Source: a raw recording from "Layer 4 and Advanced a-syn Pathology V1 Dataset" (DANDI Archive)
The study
Alpha-synuclein preformed fibrils, which seed Lewy-like aggregates, were injected into mouse primary visual cortex (V1). Neuronal calcium was then imaged there in vivo, in layer 4 (Scnn1a-Cre:GCaMP8s mice, 3-6 months after injection) and at an advanced stage (Thy1-jRGECO1a mice, 11-13 months).

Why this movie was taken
It is one of many recordings collected to follow V1 activity. This is a spontaneous activity run (spont01) in live Scnn1a-Cre:GCaMP8s mouse 1149, 6 months after injection; the file does not say whether it received fibrils or was a control. GCaMP8s, mainly in layer 4 excitatory neurons, brightens when they fire; it does not label aggregates. Two-photon, one plane, 10 frames/s. Left: fluorescence, fixed contrast. Right: dF/F of the same field against each pixel's 30th percentile in this clip, black 0% to white +108%; fine speckle is noise, embossed edges are motion. The clip covers 59.6 s, raw frames 1534-2133 of 3000, four averaged per movie frame (0.4 s), so faster events are blurred. Frames were rigidly aligned and smoothed; bleaching is uncorrected. Scale not recorded; the view may be rotated or mirrored.

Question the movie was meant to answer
What spontaneous activity do the labelled V1 neurons show, and how is it distributed across cells and time?

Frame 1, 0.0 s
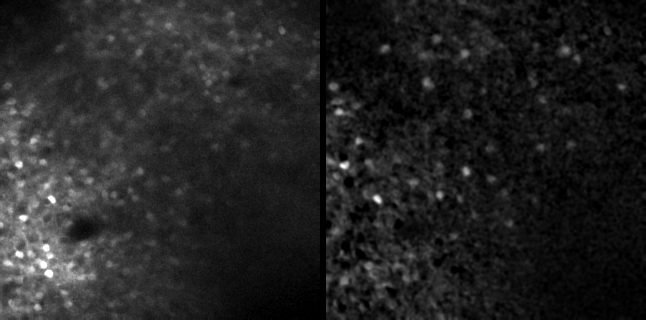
Layer 4 excitatory neurons are the main input stage of V1. They receive visual drive from the thalamus, excite one another and pass signals on to layer 2/3, while unlabelled inhibitory cells restrain them. Without a controlled stimulus, ongoing thalamic and recurrent input and behavioural state still make them fire. Each spike opens voltage-gated calcium channels, and GCaMP8s brightens as calcium enters, then dims as it is cleared. The run asks which cells fire, how often and how synchronously. Alpha-synuclein is normally presynaptic, so seeded aggregation could disturb this balance, but this mouse's treatment is unknown and aggregates are invisible here.

The network is in a sparse, distributed state. About twenty scattered somata stand clearly above their surroundings, two strongly, while most neighbours are near baseline, so no population-wide burst is under way. Active cells also lie outside the brightest cluster, whose high raw fluorescence probably reflects expression, focal plane or resting calcium as well as firing. Many soma-sized spots there look dark. These cells sit close to their own baselines and stand out because the neuropil around them is about 17% above its own, so they are not being recruited along with it, but nothing shows that they have fallen silent. The dark gap beside the cluster is probably a blood vessel, which contains no indicator and absorbs light.

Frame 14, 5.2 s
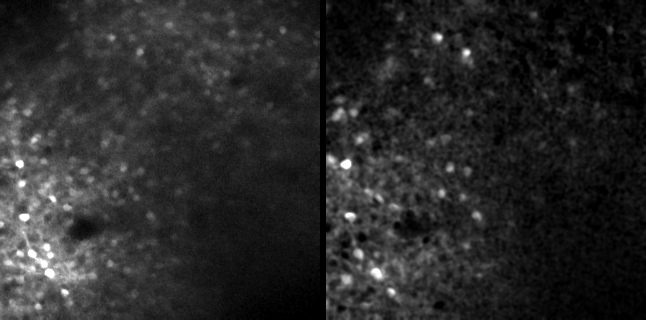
The layer 4 network stays in its sparse state with a fast turnover of active neurons, until several cells in the cluster gather loosely in time at 4.4 to 5.2 s. A neuron in the upper cluster doubles its signal at 2.0 s, peaks near 3.2 s and tapers. A cell at the upper edge jumps at 2.4 s and stays bright, and a neighbour joins it by 4.4 s. Lower in the cluster, one pair is up at 0.8 s and fading by 1.6 s. Then four or five cluster somata climb to their strongest by 5.2 s, while neuropil in the cluster reaches about 11% above its starting level. The upper field and the poorly labelled tissue end this interval where they began, so shared input to the cluster is a better explanation than a change across the whole field.

Two cells prominent at the start dim gradually, and one neuron at the cluster's edge sags and then brightens again, probably a renewed spike burst. A neighbour of that neuron, at its own baseline at first, rises from about 4.4 s.

In other work, GCaMP8s signals from single spikes fade within about a second, so the multi-second plateaus probably reflect repeated firing, and the slow declines firing that tapers off. Different local drive and inhibition could stagger the earlier cells.

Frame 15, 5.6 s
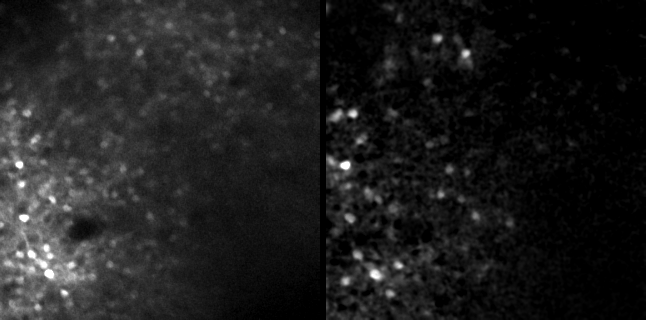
Individual layer 4 neurons keep switching on independently while the diffuse signal between them falls. Beside the brightest soma in the cluster, one cell goes from barely above baseline to bright within a single 0.4 s step, and another at the cluster's upper margin also strengthens. Such abrupt rises fit short spike bursts, with calcium entering much faster than it is cleared. The strongest neurons mostly stay up, whereas one cell above the vessel-side group and one of the upper-edge pair dim, so this is not a shared burst.

The background signal comes largely from neuropil, the dendrites and axons around the somata, plus out-of-focus cells. It drops by about 10% in one step, and by the same fraction in the cluster, the upper field and the poorly labelled tissue. The wave of input that lifted the cluster could be ending, but so uniform a fall points to something shared by the whole field. The cells slip sideways by less than a pixel without losing sharpness, so a change of focus has little support. Because the loss is shared, dimming of a single cell at this step is weak evidence that it fired less; the new onsets, which run against it, are more secure.

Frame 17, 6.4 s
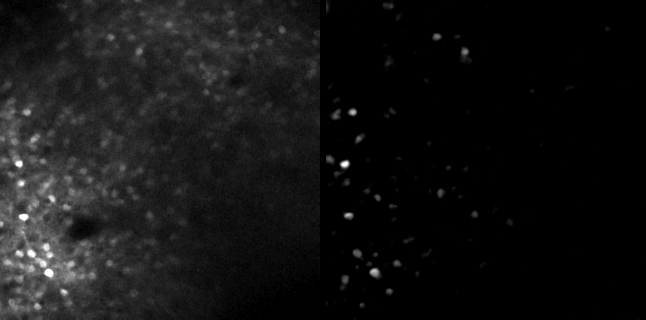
The layer 4 network loses much of its diffuse signal, but its active neurons do not shut off together. By 6.4 s fluorescence has fallen about 28% in the cluster and 23% in both the upper field and the poorly labelled tissue since 5.2 s, so neuropil and faint somata sink to or below baseline. The most active cells remain as isolated spots, including the strongest soma in the cluster and the upper-edge pair, though most are dimmer. One neuron level with the vessel instead holds or rises slightly, so its spiking probably continues.

A withdrawal of shared thalamic or recurrent input could quiet dendrites and axons across the field while strongly driven cells keep firing, or while their calcium is still clearing. In other work, V1 neuropil fluctuates coherently over at least 200 micrometres of layer 2/3 [PMC5519560]. The cells keep their outlines and sharpness, which argues against movement through the focal plane. Changing blood volume can also dim a whole field, but in mice expressing plain GFP the average change at the onset of running was about 1% [PMC12119086], far smaller than this. A brief field-wide neuropil lull is therefore the more likely reading, though a change in the light collected cannot be excluded, and the sparser pattern does not show that most neurons stopped firing.

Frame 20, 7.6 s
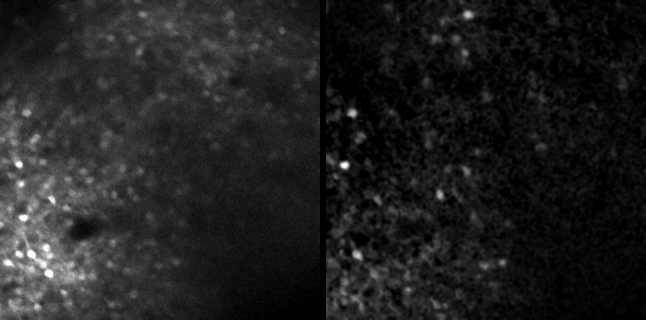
The layer 4 network's diffuse signal bottoms out at 6.8 s and then returns, while its neurons go separate ways. The recovery is nearly simultaneous: by 7.6 s the cluster, the upper field and the poorly labelled tissue have each regained about 25%, so there is no sign of a wave travelling through the tissue. Renewed input reaching dendrites and axons everywhere could do this, and the cells stay about as sharp as before, so refocusing is not needed to explain it.

Single cells are more informative when they run against this rise. The strong soma low in the cluster and another level with the vessel fade markedly while the tissue around them brightens, so their firing has probably tapered off. The brightest cell at the cluster's upper side stays high, consistent with continued spiking. One lower-cluster neuron and a cell beyond the vessel strengthen by 7.2 s, and a cell above the fading upper-edge pair appears abruptly at 7.6 s, a likely new burst. Active cells thus keep turning over without a common onset.

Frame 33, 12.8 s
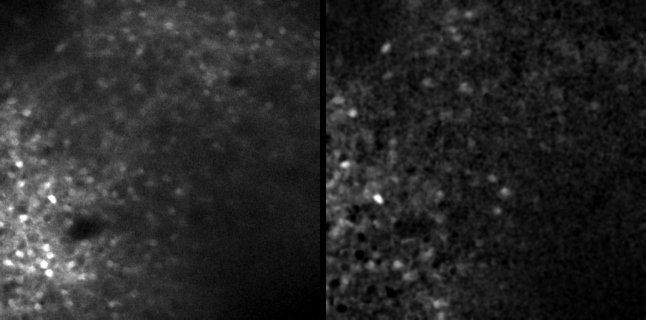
Layer 4 activity passes from one set of neurons to another over these five seconds, and the diffuse signal rises twice, at 9.6 to 10.0 s and again at 12.4 to 12.8 s. The brightest cell at the cluster's upper side stays near its maximum until 11.6 s, then eases to about 80% above baseline by 12.8 s, so its firing has probably slowed but not stopped. An elongated neuron between it and the vessel, low at 6.8 s, rises by 9.2 s, partly decays, then rises sharply at 12.8 s, which fits two spike bursts on continuing activity. A lower-cluster neuron fires for about 3 s, peaking at 9.6 s. The upper-edge cell that appeared at 7.6 s fades after 9.6 s, while one beyond the vessel is up by 10.4 s and lingers.

The lower-cluster neuron active at 7.6 s falls until it is a dark soma against brighter neuropil. Nearby bright cells persist, so reduced firing explains this better than focus. Several other somata there also stay near baseline, so the neuropil rises, possibly shared input, do not recruit every cell. Brief movement blurs the cells slightly from 10.8 to 12.0 s, but both rises in neuropil peak outside it.

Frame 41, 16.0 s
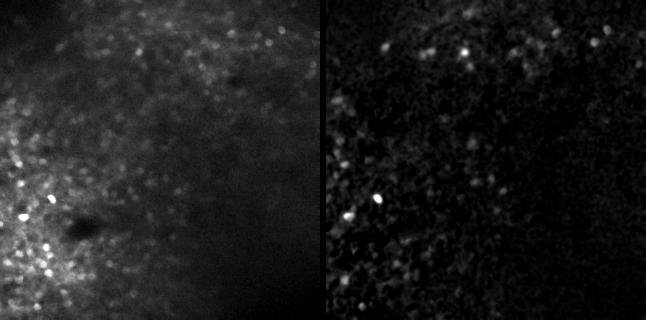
Layer 4 activity shifts toward the upper field, where neurons become active one after another instead of in one burst. One cell there climbs from about 12.4 s and is strong by 14.8 s, when a pair farther along emerges; more neighbours join by 15.6 to 16.0 s. This loose grouping in time could reflect shared thalamic or recurrent drive that brings each cell to threshold at a different moment. The cells do not become sharper meanwhile, so refocusing is an unlikely cause of the onsets.

The elongated neuron stays high for over 3 s, so its late rise was probably the start of sustained firing, not a brief burst. By contrast, a cluster neuron above it flares to nearly 90% above baseline at 13.6 s and is back near baseline by 16.0 s, which fits a short burst, and the long-bright cell above that one fades by about half. A neuron nearer the cluster's core rises from 13.6 s to a strong signal by 15.6 s. The cluster's neuropil peaks at 13.6 s and is about 14% lower by 16.0 s, so its diffuse input signal and its strongest somata part ways. The dark lower-cluster somata stay near their own baselines throughout; they stand out less by 16.0 s because the surrounding neuropil dims.

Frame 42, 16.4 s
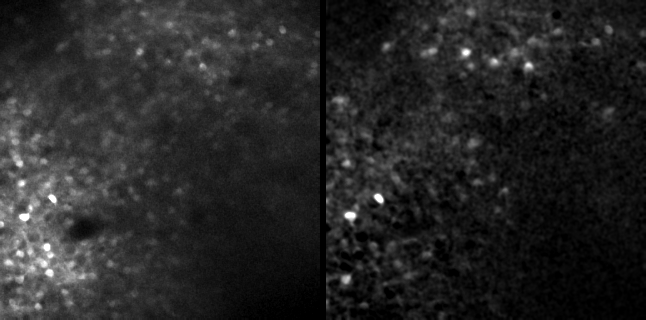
The upper field recruits two more layer 4 neurons within one 0.4 s step. Both lie just beyond the cell that has been strong there since about 14.8 s, and both go from near baseline to bright, which fits fresh spike bursts. At the same moment the farther pair and their neighbour dim, so local activity is still being handed between cells rather than building into a shared burst. The elongated neuron and the one nearer the cluster's core stay high, consistent with continued firing.

Neuropil signal also returns between the upper field and the cluster, and dark somata stand out again in the lower cluster because they remain near baseline while their surroundings brighten. The upper field gains about 10% and the poorly labelled region about half as much, so renewed input to dendrites and axons in the labelled tissue probably accounts for part of the rise, on top of a change shared by the whole field. The two new onsets are far larger and more local than either.

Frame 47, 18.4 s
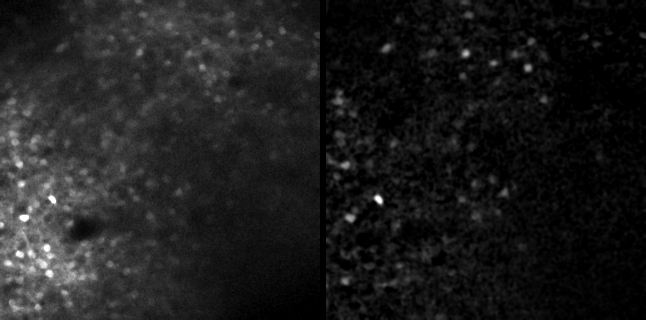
The layer 4 network recruits little that is new over these two seconds, and its active cells wind down at different rates. The two upper-field neurons that came on at 16.4 s strengthen to a peak at 17.2 s, then lose more than half their signal by 18.4 s. Because they kept rising for 0.8 s after onset, they probably fired repeatedly and then tapered off. Their earlier-active neighbour declines from 16.4 s to a plateau near 55 to 60% above baseline, and another upper-field cell peaks at 17.2 to 17.6 s and fades.

The cluster's two strongest neurons now part ways. The one nearer the core holds until 17.6 s, then loses most of its signal by 18.4 s. The elongated one stays high, more than 5 s after its rise. A shared focus change would be unlikely to separate such close cells so strongly, so spiking probably tapered in one and continued in the other.

Neuropil eases by only about 5% in the cluster and upper field by 18.4 s, perhaps as shared input weakens; embossed texture at 17.2 s shows slight sideways movement, so little can be read from so small a change.

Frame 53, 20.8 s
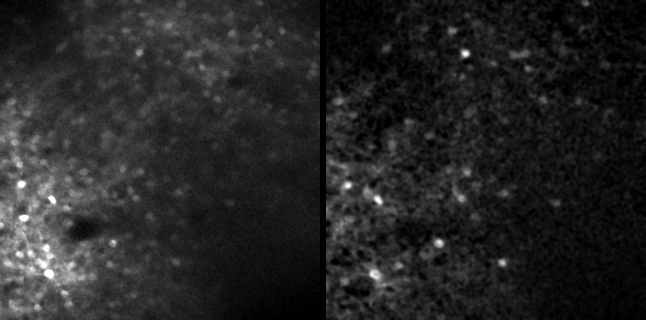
Layer 4 activity moves from the upper field back to the cluster and the tissue around the vessel, where neurons switch on in sequence. One soma in the cluster climbs steadily from about 19.2 s and is strong by 20.8 s. A lower-cluster cell and one just beyond the vessel emerge at 20.4 s, and both are strong by 20.8 s, when another farther out appears abruptly. These onsets fit fresh spike bursts, staggered but closer in time than most so far.

Neuropil in the lower cluster rises by about 10% at 20.8 s, after the first somata, and the upper field by less. Shared thalamic or recurrent drive could produce both, with some cells reaching threshold earlier, but somata that stay dark show that recruitment is selective. The poorly labelled tissue brightens too, so part of the diffuse rise is common to the field.

The elongated neuron slips to about 70% above baseline by 20.4 s, then rebounds at 20.8 s, 8 s after its sharp rise, so its firing probably slowed and picked up again. In the upper field, the longest-active neuron dips and recovers by 20.0 s. One of its two partners flares again at 19.6 s, probably a second burst, before both fade, so the two regions do not rise and fall as a unit.

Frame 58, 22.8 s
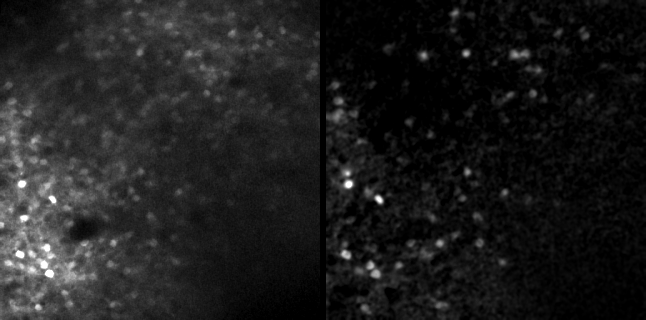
Layer 4 activity broadens: cells in both the cluster and the upper field join within about a second, while the earlier vessel-side neurons fade. About thirty somata stand clearly above their surroundings at 22.4 s, up from about twenty at 20.4 s and as many as at any earlier moment. In the upper field, one soma emerges by 22.0 s and an adjacent pair strengthens to 22.4 s. A cluster neuron that was already active then brightens further at 22.4 s as its immediate neighbour appears. Shared input could favour this loose clustering in time across regions, though individual cells still start at different moments.

One lower-cluster soma, at baseline until at least 21.2 s, is bright by 22.4 s and brighter at 22.8 s, a clear switch to probable spiking. Several cells near the vessel light up as rings, as expected for an indicator largely excluded from the nucleus.

The elongated neuron is back near its maximum at 22.0 s, 9 s after its sharp rise, so its firing probably picked up again. Neuropil peaks near 22.0 s and drops by 22.8 s, by about 14% in the upper field and 9% in the cluster and the poorly labelled tissue, without the cells losing sharpness. A fall in shared input fits this better than a change of focus.

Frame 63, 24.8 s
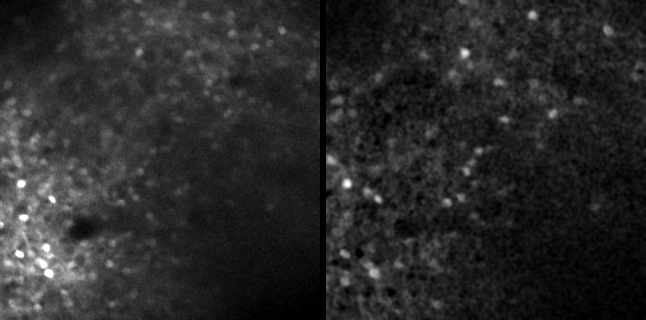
The layer 4 network hands activity to a new set of neurons while its diffuse signal recovers. Neuropil stays low until 23.2 s, then rises by 24.0 s and, after a slight dip, is higher at 24.8 s, perhaps reflecting renewed shared input. The adjacent upper-field pair fades from about 23.6 s, but the neuron beside it strengthens to 24.4 s and stays bright, probably through continued spiking. A faint streak near this cell at 24.0 to 24.4 s could be one of its dendrites, though this is unproven.

Several somata between the upper field and the vessel then emerge at 24.4 to 24.8 s, as do two near the upper edge. These fit fresh firing, but a small focus shift could swap some cells in and out.

In the cluster, the elongated neuron weakens about 12 s after its rise while its bright neighbour mostly persists. A lower-cluster neuron peaks near 23.2 s and fades, and dark somata reappear against the neuropil, so recruitment remains selective.

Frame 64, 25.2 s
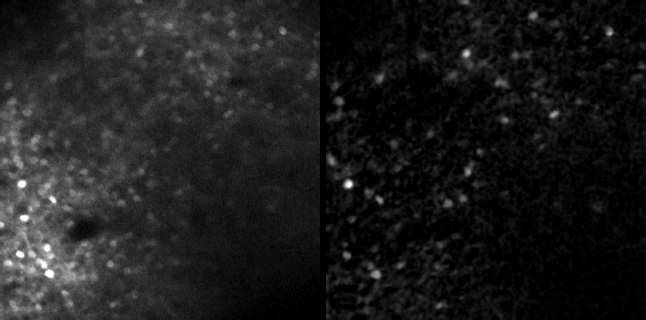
The layer 4 network loses much of its diffuse signal within one 0.4 s step, while its active neurons largely stay above baseline. Fluorescence falls by 10 to 11% in the cluster, the upper field and the poorly labelled tissue alike, leaving somata as isolated spots, much as at 6.0 to 6.4 s. GCaMP8s can dim this fast if shared thalamic or recurrent input to fine dendrites and axons stops. The somata slip sideways by about half a pixel but stay as sharp as before, so the fall is again more likely a lull shared by the neuropil, or a change in collected light, than a movement through focus.

The brightest cluster neuron holds all its signal as its surroundings dim, consistent with continued spiking. The elongated neuron drops from about 66% to 37% above baseline, more than the tissue around it, so its firing may be slowing. For the lower-cluster cells and the pair beyond the vessel, slower firing cannot be separated from the lost background. A faint spot appears at a very bright cluster soma, but the shift alone could produce it. Dark somata stop standing out because their surroundings dimmed, not because those cells began firing.

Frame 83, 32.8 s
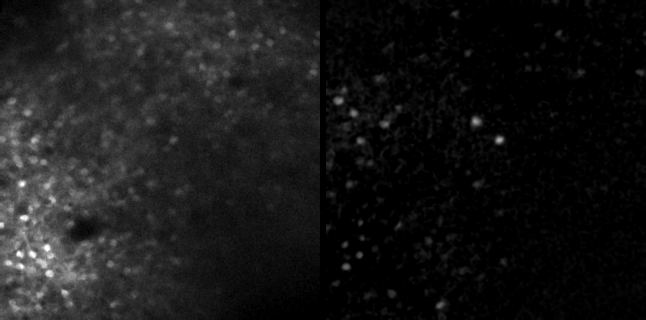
The layer 4 network replaces its longest-active neurons with new ones while its diffuse signal dips at 26.0 to 26.4 s, recovers by 30.8 s and falls again at 32.0 s. Both dips reach the poorly labelled tissue, and the cells keep their sharpness, as in the earlier lulls. The brightest cluster neuron declines steadily from 25.2 s and is faint by 28.0 s. The elongated neuron holds at about 40 to 60% above baseline until 30.4 s and is at baseline by 32.4 s. It has been continuously elevated since about 8 s, roughly 23 s, with its strongest stretch from 12.8 to 24.4 s, so its sustained firing has probably tapered off in stages and stopped.

Recruitment remains local and staggered. A neuron in the upper cluster rises by 26.4 s and stays up, probably through repeated spiking. In a lower-cluster pair bright at 27.6 s, one cell fades by 28.8 s, fitting a shorter burst, while the other stays active until about 31 s. A second lower-cluster neuron switches on at 29.2 s. One at the upper cluster peaks at 30.8 s with the neuropil, and an upper-field group is up by 31.6 s, mostly fading by 32.8 s. Two cells between the cluster and upper field, first up at 30.8 s, are stronger at 32.8 s. Their strength as the neuropil falls favours spiking over the shared background change.

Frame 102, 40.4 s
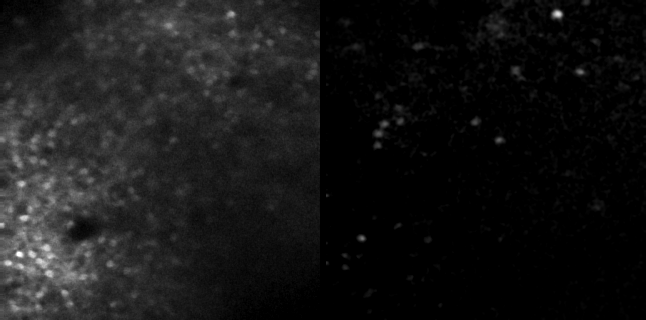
Neighbouring layer 4 neurons at the top of the cluster become active together, in the clearest local grouping so far. One of them has been up since 31.6 s. Neuropil recovers everywhere at 35.2 s from a field-wide dip at 34.8 s, but it rises furthest around this group, about 10% above the rest of the field by 35.6 s. A pair strengthens as it does, then two more somata join by 36.8 s, so shared input to this patch probably adds to the wider recovery. One soma fades by 38.0 s as another appears, and the group is dim by 40.4 s, as if its firing tapered off.

Strong cells elsewhere follow their own courses. A lower-cluster neuron is bright for about a second from 33.2 s, and another flares at 37.2 to 38.8 s and decays, both fitting brief bursts. A neuron cut by the edge of the field beside the cluster switches on at 37.6 s. An upper-edge neuron jumps at 36.8 s with a nearby pair and a small local neuropil rise, reaches its strongest by 38.0 s and remains bright at 40.4 s, probably through repeated spiking, while the pair fades.

The haze at 38.0 s comes with a slight loss of sharpness, so movement contributes there. The field dims again at 39.6 s with the cells sharp. The two cells between the regions decline, then one recovers in part at 39.2 s against that fall, which favours renewed firing.

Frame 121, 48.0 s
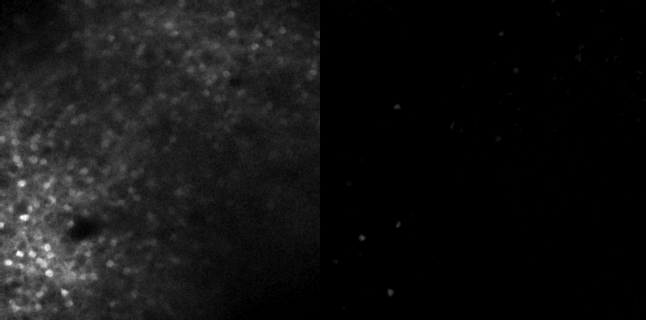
The layer 4 network passes through another local grouping, then falls to its quietest state so far. By 42.4 to 42.8 s, neurons between the top of the cluster and the upper field have brightened along with their neuropil, including two strong upper-field cells and one at the cluster's outer margin. About twenty somata are active, fewer than at 22.4 s, but they lie along one belt. Neuropil there is about 10% higher, relative to baseline, than in the lower cluster or the poorly labelled tissue, which favours shared thalamic or recurrent drive to the belt. The haze at 41.6 s, by contrast, covers the whole field.

The cells then separate: most of the belt dims by 44.0 s, the two upper-field neurons fade over the next few seconds, and a lower-cluster neuron becomes strong at 43.6 s and lasts past 45.6 s, probably through repeated spiking. The upper-edge neuron has largely faded by 42.8 s.

At 47.6 to 48.0 s no soma stands far above its surroundings, and fluorescence at 47.6 s is about 20% below its usual level in dim and bright tissue alike. The fall takes about 2.5 s, too fast for bleaching, and the cells stay sharp, so focus drift has little support. A lull in firing and in neuropil input is likely, though a change in collected light could deepen it. Cluster somata remain bright in raw fluorescence, supporting the earlier view that this brightness is not firing alone.

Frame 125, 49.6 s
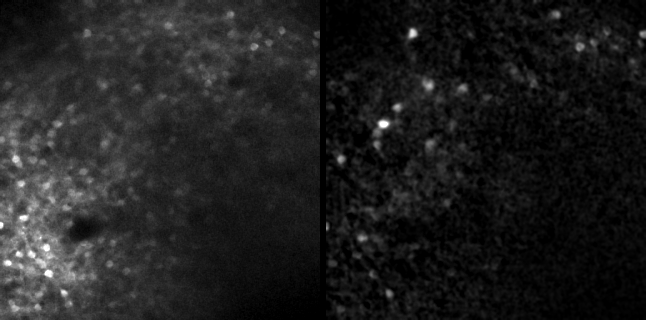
Layer 4 neurons between the top of the cluster and the upper field climb out of the lull together, in a staggered local recruitment. At 48.4 s the diffuse signal returns across the whole field, and one soma of this belt rises with it. By 48.8 s a close pair is bright: one cell peaks and then eases, while its partner keeps climbing to become the strongest cell by 49.2 s. Another soma joins by 49.2 s, a neuron near the upper edge becomes strong by 49.6 s, and two dim spots appear beside the strongest cell, probably neighbouring somata.

The first step of the recovery, 13 to 19% from 48.0 to 48.4 s, includes the poorly labelled tissue, so it is not specific to this patch. Over the next 0.8 s the belt's neuropil pulls ahead, to about 10% above the rest of the field, as its somata switch on. Shared thalamic or recurrent drive to this patch could bring each cell to threshold at a different time. By 49.6 s the remaining tissue has risen too. The cells are equally sharp in the lull and afterwards, so a brief drop in shared activity fits the darkness at 48.0 s better than movement does, and so quick a recovery rules out bleaching.

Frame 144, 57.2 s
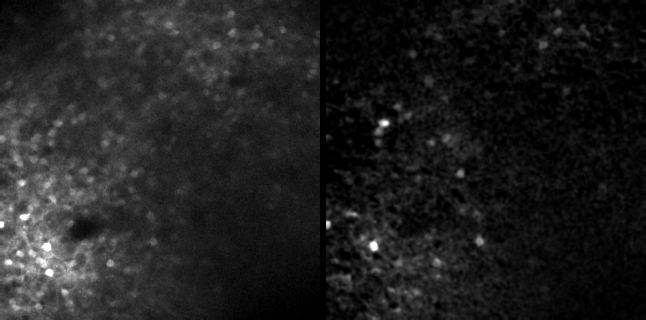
Layer 4 activity narrows to a persistent group at the top of the cluster and a neuron cut by the field's edge, then returns to the lower cluster. The group's strongest cell stays well above baseline throughout, but waxes and wanes: near maximum until 51.6 s, about half that at 52.8 s, high again at 54.0 to 55.6 s, and weaker at 56.4 s. Of the two dim spots beside it, one matches its brightness by 50.8 s and repeats the dip and the return before fading to a weak signal by 57.2 s. The other fades sooner and returns more weakly by 55.2 s. These separate but related time courses support the earlier reading that the spots are neighbouring somata, and shared local drive could produce the common rhythm. The edge neuron is very bright from 50.4 to 52.8 s and again near 55.6 s. The neuron near the upper edge, meanwhile, winds down.

Fluorescence falls across the field at 52.0 to 53.2 s and at 55.6 to 56.0 s, even in poorly labelled tissue, with the cells still sharp. The group dims during both falls but survives, so these look like partial lulls in shared activity rather than silences of the network.

By 57.2 s, a lower-cluster neuron near the vessel is very bright after being at baseline at 56.0 s, fitting a fresh burst. Surrounding neuropil and a soma beyond the vessel also rise, perhaps through renewed shared input, while the cell between the regions, up since 54.8 s, persists.

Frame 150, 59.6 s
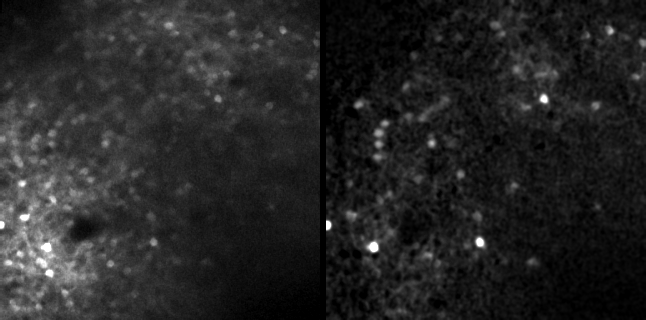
The layer 4 network ends the clip by recruiting the upper field while activity persists near the vessel. One upper-field neuron emerges at 57.6 s, brightens by 58.0 s, eases, then climbs to its strongest by 59.2 to 59.6 s, fitting two bouts of spiking. Neuropil around it rises at 59.2 s as a cell to its side brightens. The poorly labelled tissue gains a similar fraction, so most of this rise is common to the field and only the somata show clearly local recruitment.

The lower-cluster neuron stays at the top of the measured range, so its earlier "fresh burst" became sustained firing, and the neuron at the field's edge is equally bright. The soma beyond the vessel strengthens sharply at 59.2 s. At the top of the cluster, the long-dominant cell fades while three neighbours in a row beside it strengthen, so activity is passed on locally.

Across this minute, spontaneous activity is sparse and staggered, with loose local groupings and elevated signals that last from about a second to over 20 s. It rides on field-wide rises and falls of the diffuse signal. No field-wide synchronous burst of somata is seen, and none of this shows whether the mouse received fibrils.

